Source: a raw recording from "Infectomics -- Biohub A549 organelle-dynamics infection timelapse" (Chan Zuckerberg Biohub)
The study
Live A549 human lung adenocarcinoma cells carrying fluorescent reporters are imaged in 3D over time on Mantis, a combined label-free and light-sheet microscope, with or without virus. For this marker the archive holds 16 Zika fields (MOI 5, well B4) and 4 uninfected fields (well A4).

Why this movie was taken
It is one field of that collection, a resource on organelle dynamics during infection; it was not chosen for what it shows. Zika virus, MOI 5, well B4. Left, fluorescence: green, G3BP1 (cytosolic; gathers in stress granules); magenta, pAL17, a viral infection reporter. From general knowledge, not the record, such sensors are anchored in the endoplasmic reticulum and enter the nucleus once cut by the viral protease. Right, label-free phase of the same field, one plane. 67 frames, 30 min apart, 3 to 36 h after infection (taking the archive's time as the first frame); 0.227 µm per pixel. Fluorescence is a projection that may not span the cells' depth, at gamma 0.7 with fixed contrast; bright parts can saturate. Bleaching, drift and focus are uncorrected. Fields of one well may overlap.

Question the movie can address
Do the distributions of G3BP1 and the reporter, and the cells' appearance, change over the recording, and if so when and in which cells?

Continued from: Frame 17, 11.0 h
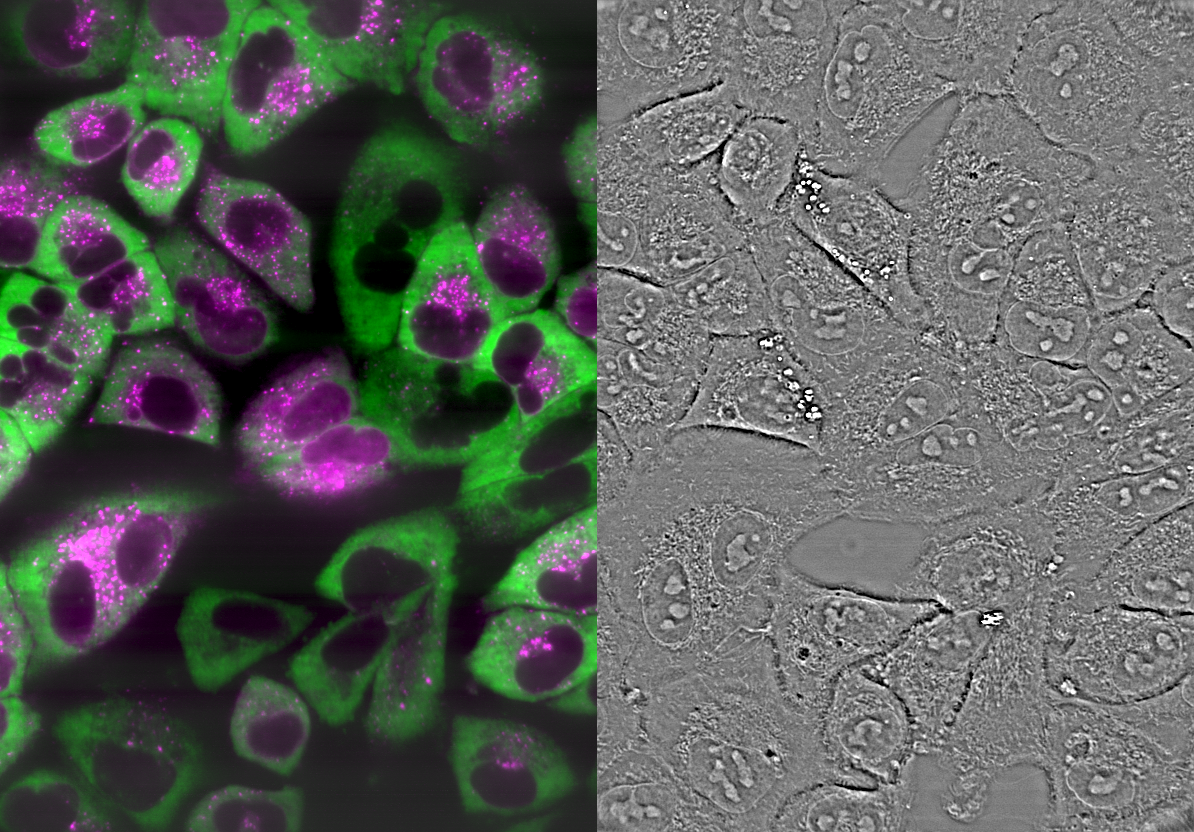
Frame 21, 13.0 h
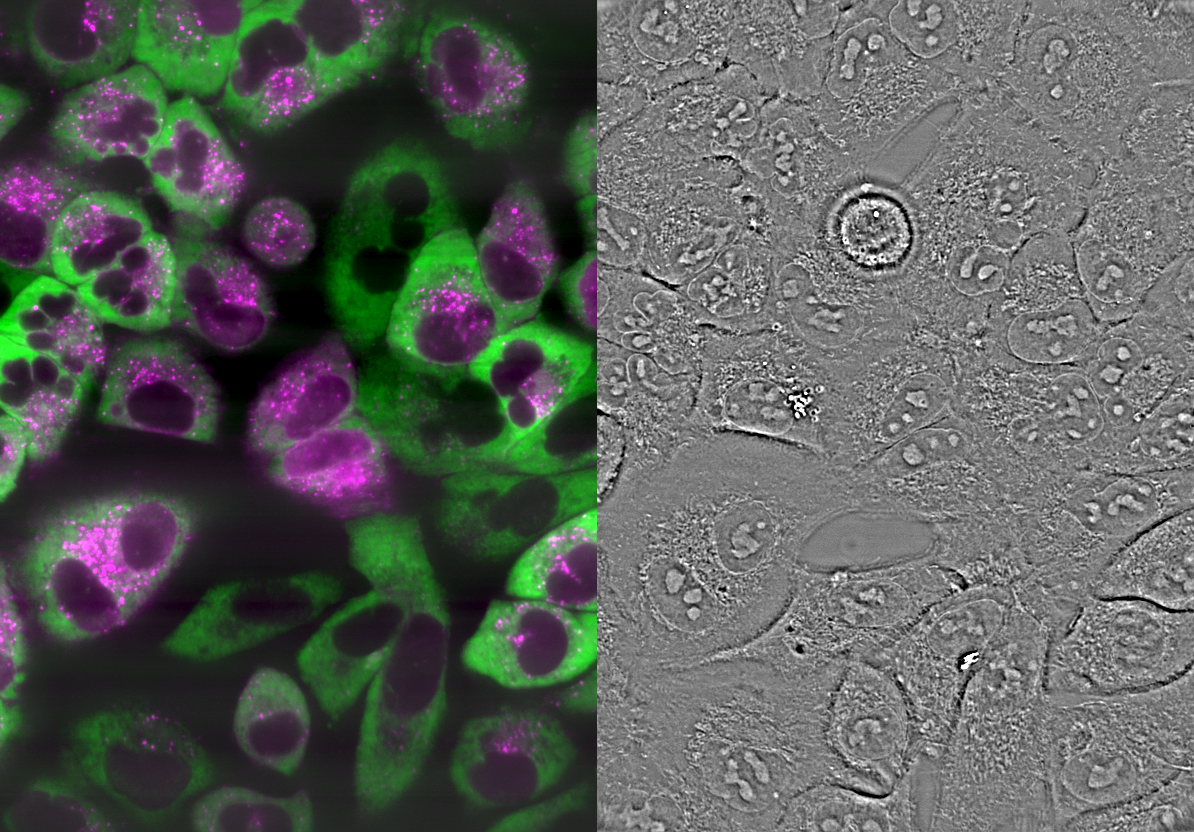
Nuclei of recently divided cells are being remodelled after mitosis. The two daughters born at 10.5 h have nearly smooth nuclei at 11 h; these indent by 12 h and become deeply lobed by 12.5–13 h, while each cell spreads and keeps its G3BP1. The pair born at 9 h also has strongly lobed nuclei. Because the newest nuclei began smooth, failed chromosome segregation alone, which I favoured for the edge daughters, is a poorer explanation here. Cytoskeletal forces or membrane crowding indenting a soft early-G1 envelope are plausible. Uninfected fields of the same collection contain similarly lobed nuclei from their first frames, so lobing is a habit of these A549 cells and is not by itself a sign of Zika.

The neighbouring spindle-shaped cell narrows, puncta overlie its nucleus at 12 h, and by 12.5 h it is round, with scattered puncta and no visible nucleus. It probably entered mitosis, though without a visible plate, detachment or death remains possible.

G3BP1 forms no clear stress granules, and nuclear reporter shows no sustained rise.

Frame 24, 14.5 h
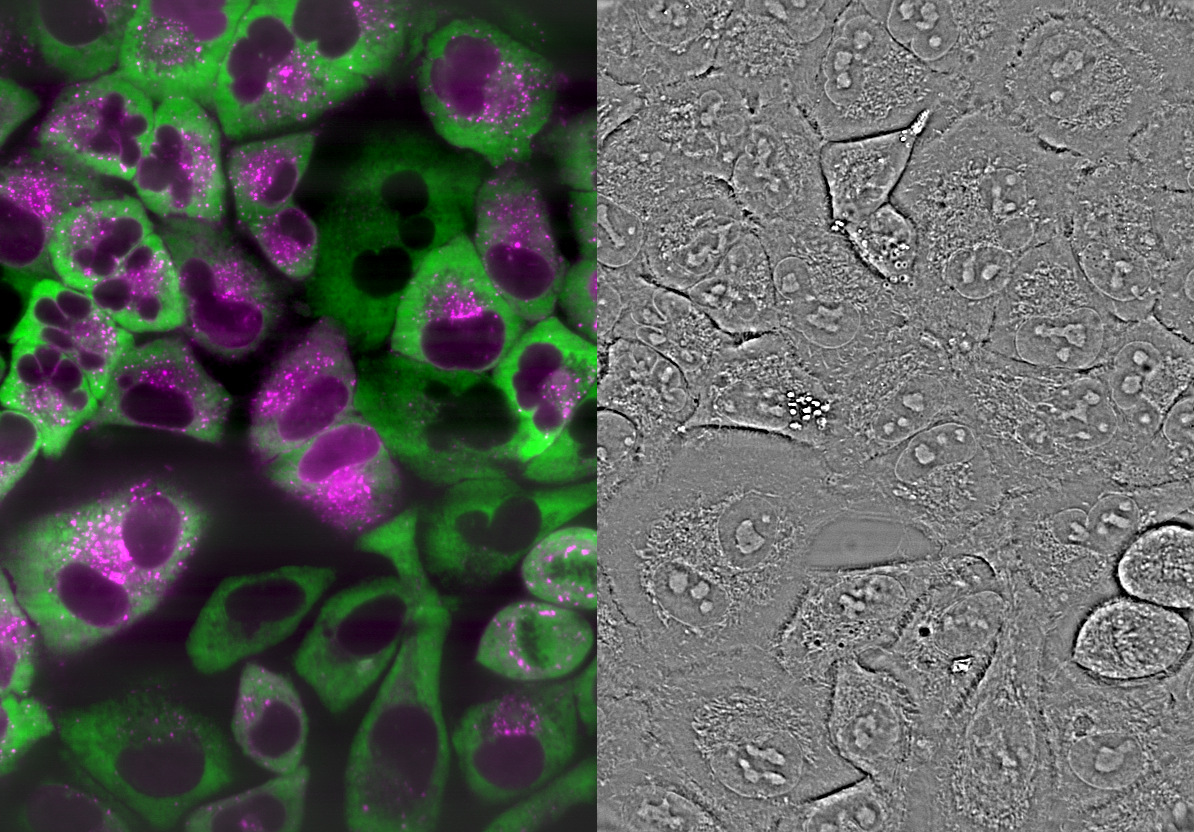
One broad cell at the upper right edge of the group now gives the first sign of reporter release. Its nuclear reporter, well below that of the surrounding cytoplasm until 14 h, reaches about 80% of it by 14.5 h and fills the nucleus evenly. Viral protease freeing the reporter would fit, although one cell over half an hour is thin evidence. No comparable step is clear in most other nuclei.

The rounded spindle cell was in mitosis, which settles the earlier doubt about detachment or death. By 13.5 h it has become two small round daughters, by 14 h one has spread, and by 14.5 h both have flattened beside each other with G3BP1-excluding nuclei and regrouped puncta.

Two neighbouring cells with bright G3BP1 at the opposite edge enter mitosis about half an hour apart. The lower loses its nuclear outline and rounds by 14 h, and the upper follows by 14.5 h; ragged G3BP1-poor areas probably mark chromosomes, and puncta scatter. Cycling thus continues.

The earlier lobed nuclei persist. In one cell, puncta shift off the nucleus and it looks darker, showing how overlap can mimic nuclear reporter. G3BP1 forms no clear stress granules.

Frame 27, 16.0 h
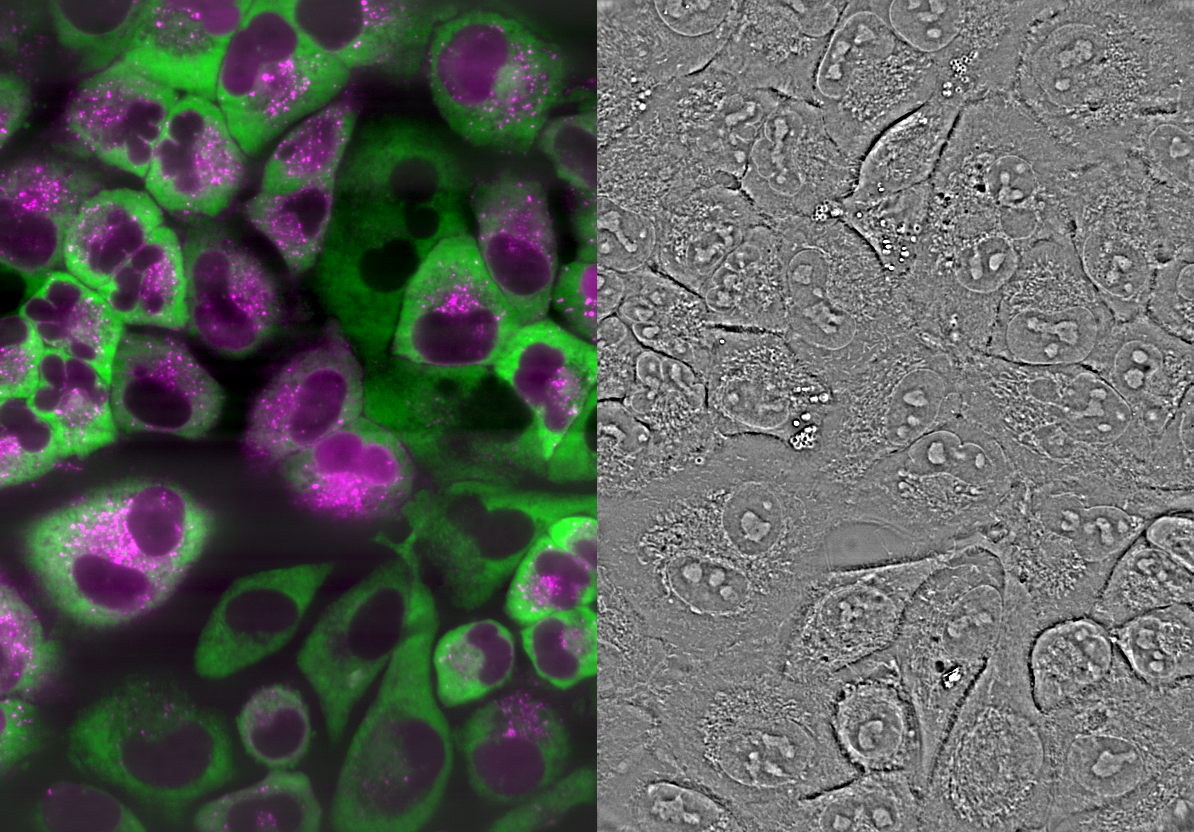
Nuclear reporter now climbs in several cells, the first change beyond motility and division. In the broad upper right cell it draws level with the cytoplasm by 15 h. A top cell follows by 15.5 h, and the lower central cell, always the brightest, rises between 15 and 16 h. Viral protease freeing the reporter would fit, since these cells keep intact nuclei. In the upper right cell a soft, G3BP1-rich zone also forms in the nuclear notch from 14.5–15 h. Flaviviruses gather ER into perinuclear replication compartments, from about 16 h in Zika-infected HeLa cells [PMC10754076], and G3BP1 fractionates with Zika replication complexes [PMC6613768]; this zone could be such a compartment, but no viral protein is labelled.

The lower central nucleus is smooth at 15 h but deeply indented by 15.5–16 h, facing dense juxtanuclear reporter, without dividing. My early-G1 explanation for lobing is therefore too narrow; pressure from juxtanuclear membranes would fit.

In the rounded pair, the lower cell becomes two daughters by 15 h, and the upper follows by 16 h. The spindle cell's daughters spread without deep lobing. A small cell nearby rounds while keeping its nucleus. G3BP1 forms no clear stress granules.

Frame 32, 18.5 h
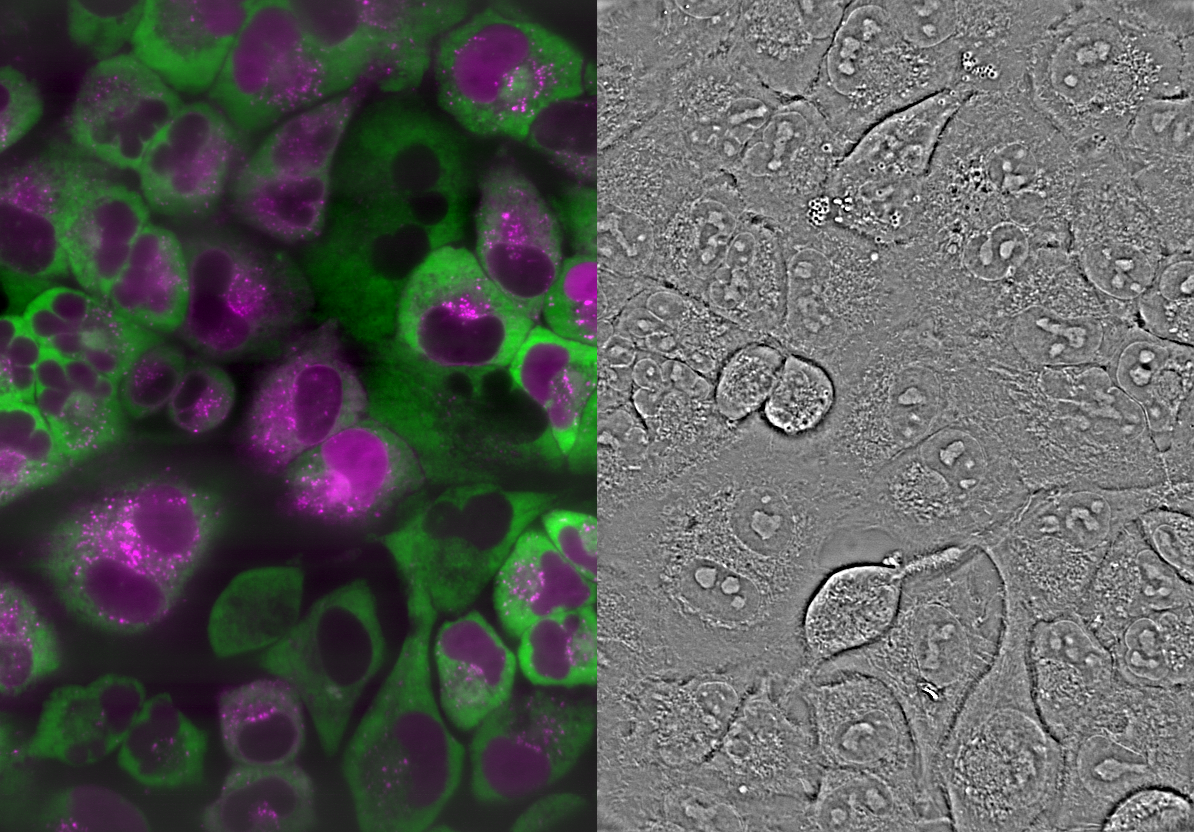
Reporter release is spreading through the field. The lower central cell's nuclear reporter stays high from 16 to 18.5 h, brightest as the nucleus rounds up at 17–18.5 h, which should add some projected thickness. Its upper neighbour does not follow, but the upper right cell, a top cell, a cell at the right edge and the multilobed nuclei at the left edge all brighten gradually. The share of nuclei brighter than their own cytoplasm rises to about one in five by 18 h, whereas uninfected fields stay near one in twenty. Viral protease activity is the simplest reading. The lower central cell's deep indentation has disappeared, so that deformation was reversible, while the edge daughters' lobes persist.

Cycling continues. The cell left of the central pair rounds by 17.5 h, has two daughters by 18 h and G3BP1-excluding nuclei by 18.5 h. A reporter-poor cell lower down divides around 17.5 h, and its daughters' nuclei already look lobed by 18.5 h. A nearby reporter-poor spindle cell then rounds, probably entering mitosis.

The small rounded cell respread without dividing, so its rounding was contraction. G3BP1 forms no clear stress granules; both labels dim together at 18.5 h, probably an imaging change.

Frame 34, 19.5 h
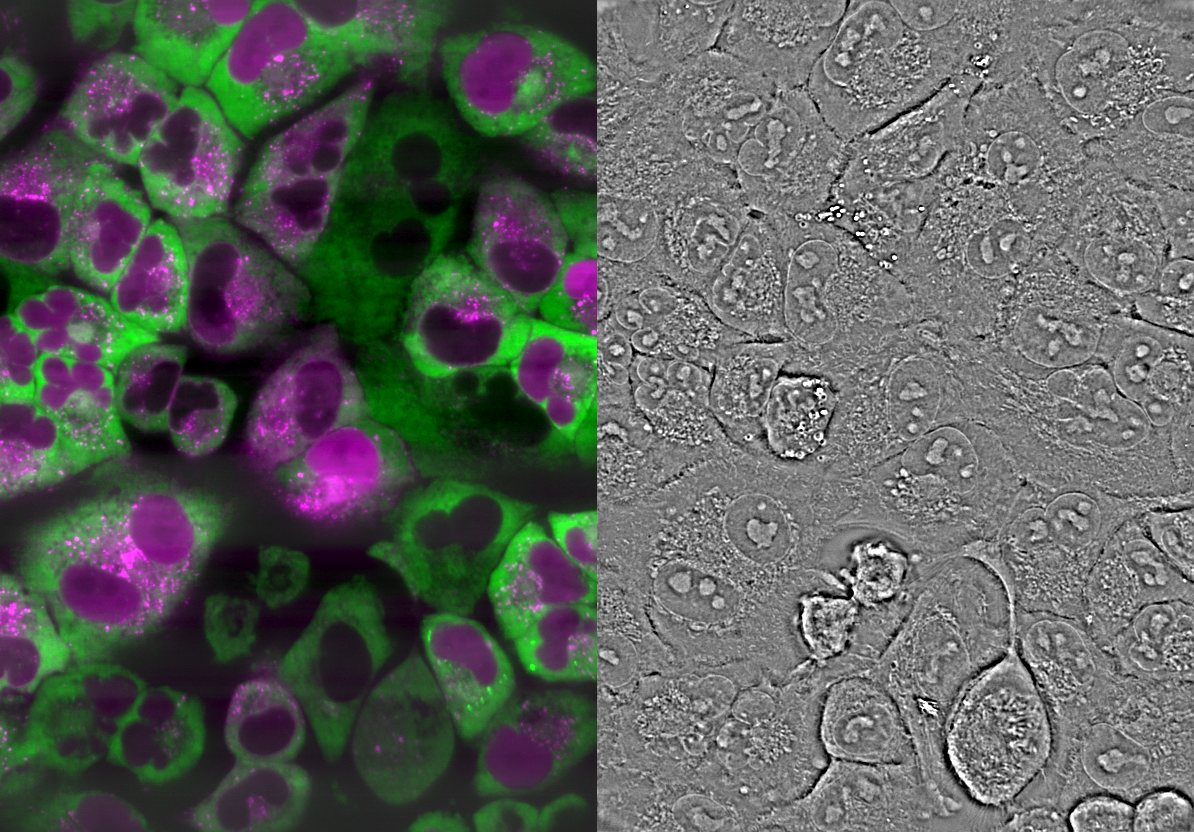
Nuclear reporter is now high in many cells, so probable cleavage is no longer confined to the central cell. Between 19 and 19.5 h the multilobed edge nuclei, two upper cells, cells at the right edge and the lower central cell are all bright, and the large binucleate cell's nuclei are filling. Over a quarter of nuclei exceed their own cytoplasm, against about one in twenty in uninfected fields. The upper central cell and several others stay dark, so neighbours differ widely in timing.

The field keeps cycling. The reporter-poor spindle cell is round at 19 h, with ragged G3BP1-poor areas that are probably chromosomes, and becomes two small, blebbing daughters by 19.5 h. A rounded cell at the lower edge also yields two daughters. The cell with the long trailing process loses its nuclear outline and swells into a teardrop by 19.5 h; its nuclear reporter spreads through the cytoplasm, showing how envelope breakdown resets this readout. The daughters beside the central pair flatten, and their nuclei indent within about 1.5 h of division.

G3BP1 regains brightness, supporting an imaging dip. In one reporter-positive cell, its juxtanuclear G3BP1 turns granular with a few small bright spots from 19 h, possibly early condensates.

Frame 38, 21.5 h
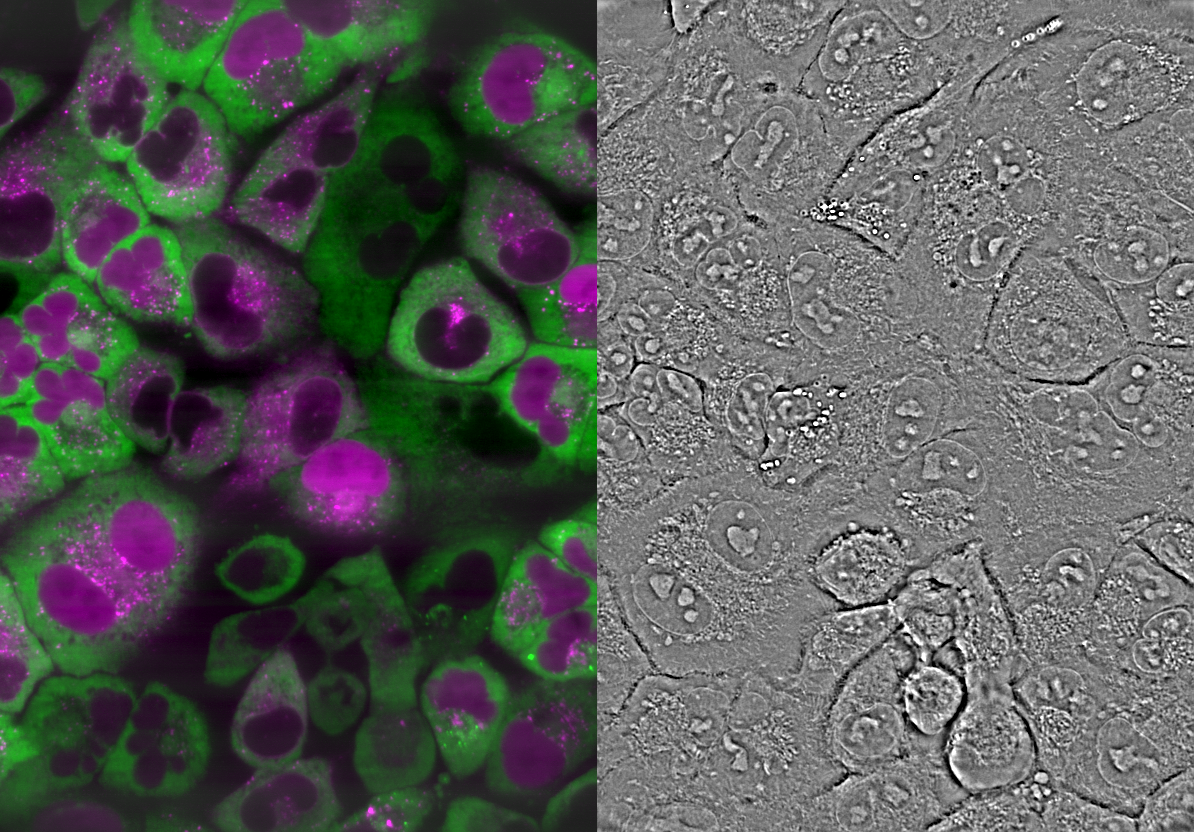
G3BP1 now condenses in two neighbouring cells with different reporter readouts. The reporter-poor cell with the heart-shaped nucleus has smooth G3BP1 at 19.5 h but several bright cytoplasmic spots by 20 h, some remaining at 21.5 h. Its neighbour, whose nucleus is filled with reporter, builds brighter spots in the G3BP1-rich zone beside its nucleus. Condensation can therefore accompany probable protease activity, while in the heart-nucleus cell reporter is too weak to judge infection. Mechanical or metabolic stress from nearby rounding cells is also possible, but uninfected fields show no such spots.

Nuclear reporter keeps spreading: both nuclei of the large binucleate cell brighten as its juxtanuclear puncta disperse, and a pair of upper-left cells with lobed nuclei fills from about 20.5 h. A third of nuclei now exceed their cytoplasm.

Cycling continues. The teardrop cell apparently divides by 21 h, and the adjacent spindle cell rounds then and splits into two blebbing daughters by 21.5 h. The reporter-poor daughters regain nuclei and spread. Above them, another cell's nucleoli fade while puncta enter its nuclear cleft and G3BP1 stays excluded, probably prophase.

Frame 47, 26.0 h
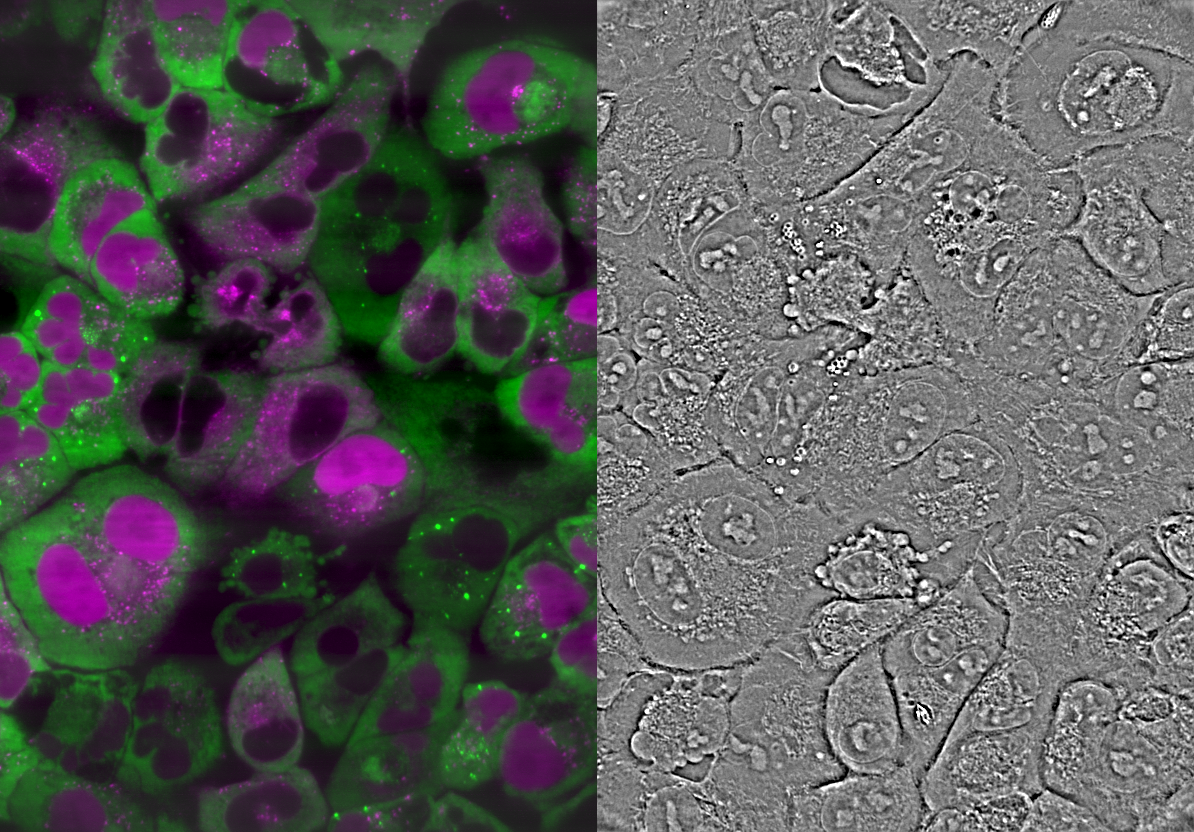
G3BP1 now condenses in several cells, so the stress response is no longer confined to two neighbours. Discrete spots in the field roughly double from 23.5 to 26 h, while uninfected fields stay at background. The reporter-poor cell with the earlier spots keeps forming them. The multinucleate cell is smooth at 23.5 h, studded with spots at 24–25 h, and by 26 h has fewer spots and a soft G3BP1 patch between its nuclei. Spots also multiply among the edge cells with reporter-filled, lobed nuclei. These are probably reversible stress granules. Viral RNA activating the kinase PKR could stall translation, though Zika often suppresses granules elsewhere [PMC6613768].

Two upper cells with reporter-filled nuclei acquire large G3BP1-free crescents: one opens them at 22.5–23.5 h and largely closes them by 24.5 h; the other's grow from 23.5 h. ER swelling or fused macropinosomes would fit, and recovery shows crescents are not immediately lethal. Nuclear reporter becomes strong in the upper-left pair and the binucleate cell.

The prophase cell divides by 23 h. Another, intact at 25 h, shows a metaphase plate at 25.5 h and is two blebbing daughters by 26 h. A small reporter-poor cell blebs, smooths and blebs again, retaining G3BP1.

